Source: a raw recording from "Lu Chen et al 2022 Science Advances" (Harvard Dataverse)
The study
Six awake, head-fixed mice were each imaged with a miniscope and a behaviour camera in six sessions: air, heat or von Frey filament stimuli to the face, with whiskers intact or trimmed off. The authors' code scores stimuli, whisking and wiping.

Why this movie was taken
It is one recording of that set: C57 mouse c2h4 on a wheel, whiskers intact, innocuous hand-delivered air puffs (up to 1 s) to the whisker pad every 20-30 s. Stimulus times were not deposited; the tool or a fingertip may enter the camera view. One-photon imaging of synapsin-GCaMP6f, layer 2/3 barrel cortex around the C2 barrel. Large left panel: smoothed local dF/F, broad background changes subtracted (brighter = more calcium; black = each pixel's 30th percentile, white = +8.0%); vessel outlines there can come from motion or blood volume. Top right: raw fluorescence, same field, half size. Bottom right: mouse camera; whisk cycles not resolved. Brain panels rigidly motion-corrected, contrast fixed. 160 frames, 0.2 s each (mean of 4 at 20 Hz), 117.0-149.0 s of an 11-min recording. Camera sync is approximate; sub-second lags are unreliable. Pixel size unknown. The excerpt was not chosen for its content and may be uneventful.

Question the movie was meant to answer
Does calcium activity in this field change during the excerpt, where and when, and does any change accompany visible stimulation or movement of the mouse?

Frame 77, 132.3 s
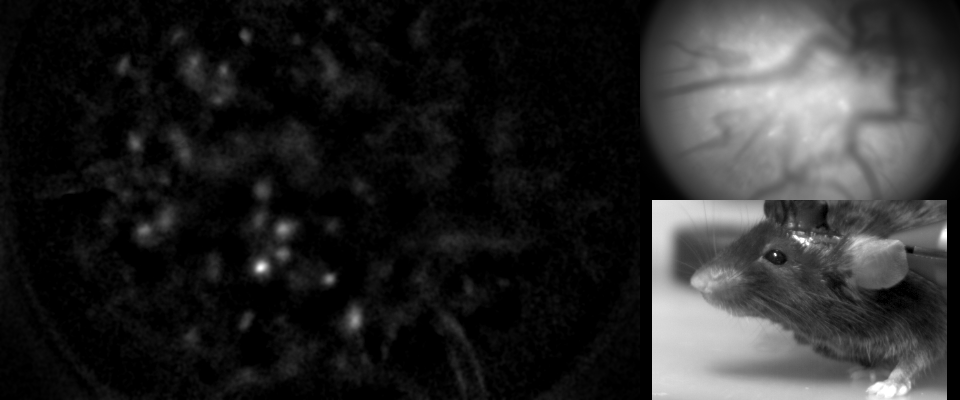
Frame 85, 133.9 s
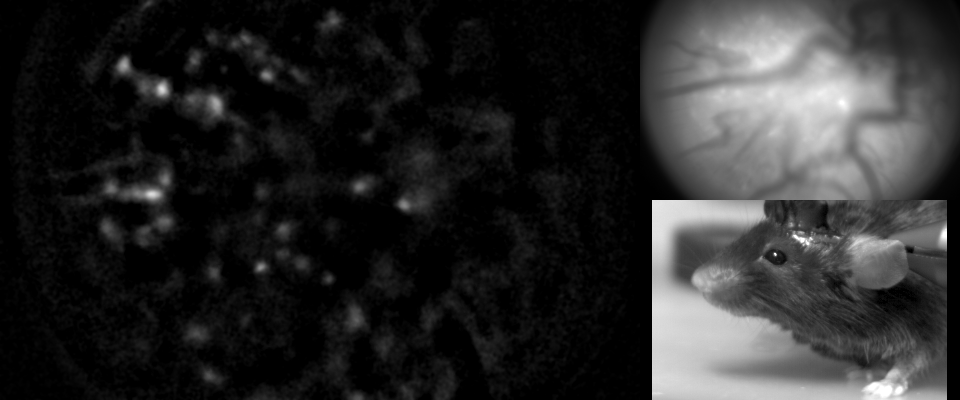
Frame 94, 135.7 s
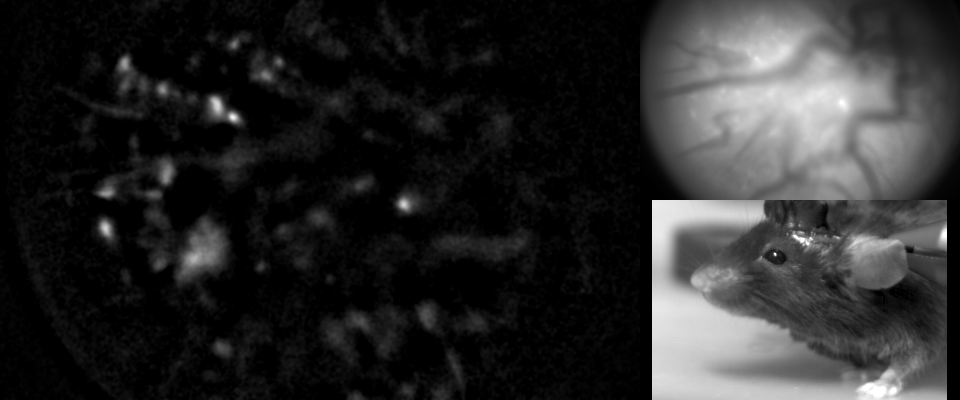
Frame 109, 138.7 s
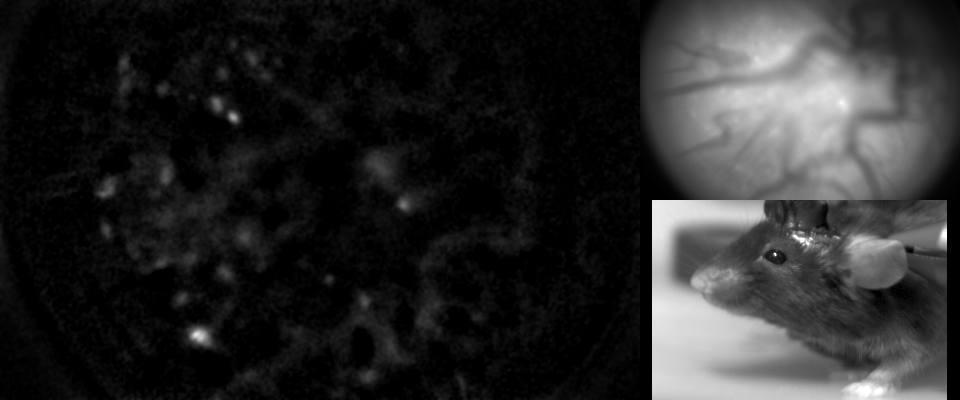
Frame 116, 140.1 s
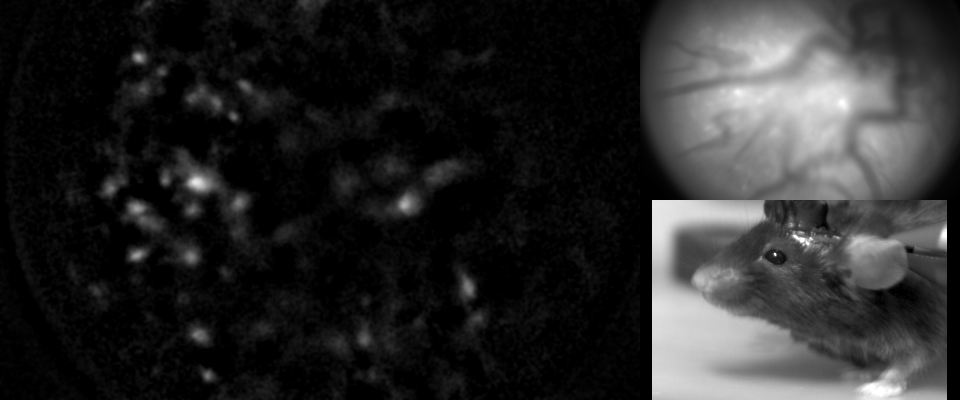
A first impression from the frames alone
The soft patch appears to travel sideways, not just swell. Seen: at 134.3 s the patch begins close to the site of the large soma active after the first probable puff. Its centre then lies progressively farther toward the vessel's far end at 135.1 and 135.7 s. At 136.1 s its peak lies at the far margin, and by 136.9 s the remaining signal includes a soma-sized source beyond it. This is a shift of several soma widths in about 2.5 s while nearby compact sources stay in place. The notes describe growth and fading but no direction. Inference: a slow local wave of neuropil or deeper-cell activity, or staggered activation of overlapping blurred cells. The speed is far below that expected of a direct sensory volley or axonal conduction. Synapsin expression makes an astrocytic calcium wave less likely.

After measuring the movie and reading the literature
Drifting glow may be neighbours firing in turn
In one event, a soft glow in mouse whisker cortex shifted sideways over about one and a half seconds, which could be fixed, blurred neighbouring cells lighting in turn by chance, although a slow local wave is not ruled out.

What is still missing comes first. The decisive test, whether the same cells light in the same order more often than chance over the full session, cannot be run on 32 s. One test I first relied on failed its control: small bright sites stay still inside the moving glow, but simulated waves passing through a fixed bright texture leave near-stationary sites too. It therefore does not separate cells firing by chance from a wave recruiting fixed cells.

What is seen, in one event of one mouse, is that between 134 and 136 s a soft glow shifts. Its bright centre moves about 37 pixels, near three compact-cell widths, and half-rise time advances smoothly over about 1.5 s. Raw unsubtracted fluorescence shows it, with motion at most 0.06 half-size pixels and no saturation. No puff tool or obvious face movement is visible in the sampled frames during it.

Several measurements favour a wave or are neutral: the smooth timing gradient, a 20-pixel shift of the broad glow with compact sites masked, and a near tie between two fixed sources and one constant-speed source. Footprints learned elsewhere did no better than flipped controls.

Other measurements favour fixed sources in turn. The start site lights alone after the first probable puff, and the end site lights at frames 56, 116 and 124 without the start. The source 'beyond' the patch is lit before the patch finishes brightening, and another lights later on the opposite side. The sequence after the first puff runs the other way. Three fixed sources explain 0.90 of the variance, with more parameters. Above all, 7 of 20 surrogates with fixed footprints shifted independently in time held an equally strong drift. A matching strong event occurred in 1 of 5 other movies, where 5 of 10 surrogates also had one.

Processing could contribute to the appearance: one-photon projection and 0.2-s averaging merge neighbours into one smooth glow, and a short excerpt gives one event. It did not create the brightness shift itself, which is in the raw panel.

The best reading (inference, about 68%) is fixed overlapping sources lighting in turn; a slow recruitment wave holds about 25%. Cell type and cause are untested. The nearest paper opened shows sequential discrete modules appearing as waves; only this calcium example is new. The record does not mention it, and the source paper could not be found.

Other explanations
(1) A slow local recruitment wave through neurons or neuropil, about 25%. For: smooth timing gradient; broad remainder still shifts with compact sites masked; stationary sites are compatible with it. Against: separate use of the ends, opposite order after the first puff, and equal drifts in 7 of 20 surrogates. The needed test, the same order repeated above chance across the 11-min session, cannot be run on this excerpt. (2) Astrocytic or aberrant AAV-type calcium wave, about 4%. For: slow, confined. Against: rise of about 0.6-0.7 s at the ends, synapsin promoter, and no microwaves in neocortex in the closest report. No marker or scale to test it. (3) Motion, vessel, focus or subtraction artefact, about 3%. Against: motion <=0.06 px and shift in raw data. Focus not measured. (4) Puff-driven spread: not supported in sampled camera frames; whisking is not resolved.

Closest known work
Nearest: PMC10942589 (Orsher et al., eLife 2024), opened in passages: discrete stationary modules activated in sequence appear as travelling waves under blurred sampling (EEG simulation, analytical model, turtle cortex spiking). Same: fixed sources in turn can look like motion. Differs: no calcium imaging, other species and scale. Left as new: only one example in a one-photon calcium movie of mouse barrel cortex. PMC11265795 (synapsin-AAV calcium microwaves, eLife 2024), opened in passages: hippocampus, 200-300 um, 5-25 um/s, none in V1 or somatosensory cortex (n>20 mice). Same: slow, confined, synapsin-driven GCaMP. Differs: region; scale here unknown. PMC11784861 (touch-evoked waves in barrel cortex, Sci Adv 2025), opened in passages: LFP waves within about 200 ms of touch. Same: area, awake mouse. Differs: faster, stimulus-locked, electrical. PMC9205633 (Minian, eLife 2022), opened in passages: overlap and out-of-focus light contaminate one-photon signals; method only. PMC7615062 (MEG waves explained by two sources): abstract only.

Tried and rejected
Motion and saturation: rejected. Background subtraction creating the shift: rejected. Stationary fine sites as proof against a wave: withdrawn, because simulated waves through fixed texture give them too. The fixed-source simulation also gave shorter tracks (longest 7 frames) than the real data (13-16). Outside-event footprints: uninformative. Free-centre Gaussian: poor fit and not a fair wave test, replaced. Loose drift counts: c2h3 (26) and c2h6 (35) exceed their surrogate counts (5-20 and 6-29), but surrogates give fewer candidates; as a fraction of candidates real is 0.29 and 0.32 v surrogate 0.38 and 0.36. Surrogates break real correlations between cells, so they test chance, not causal sequence.

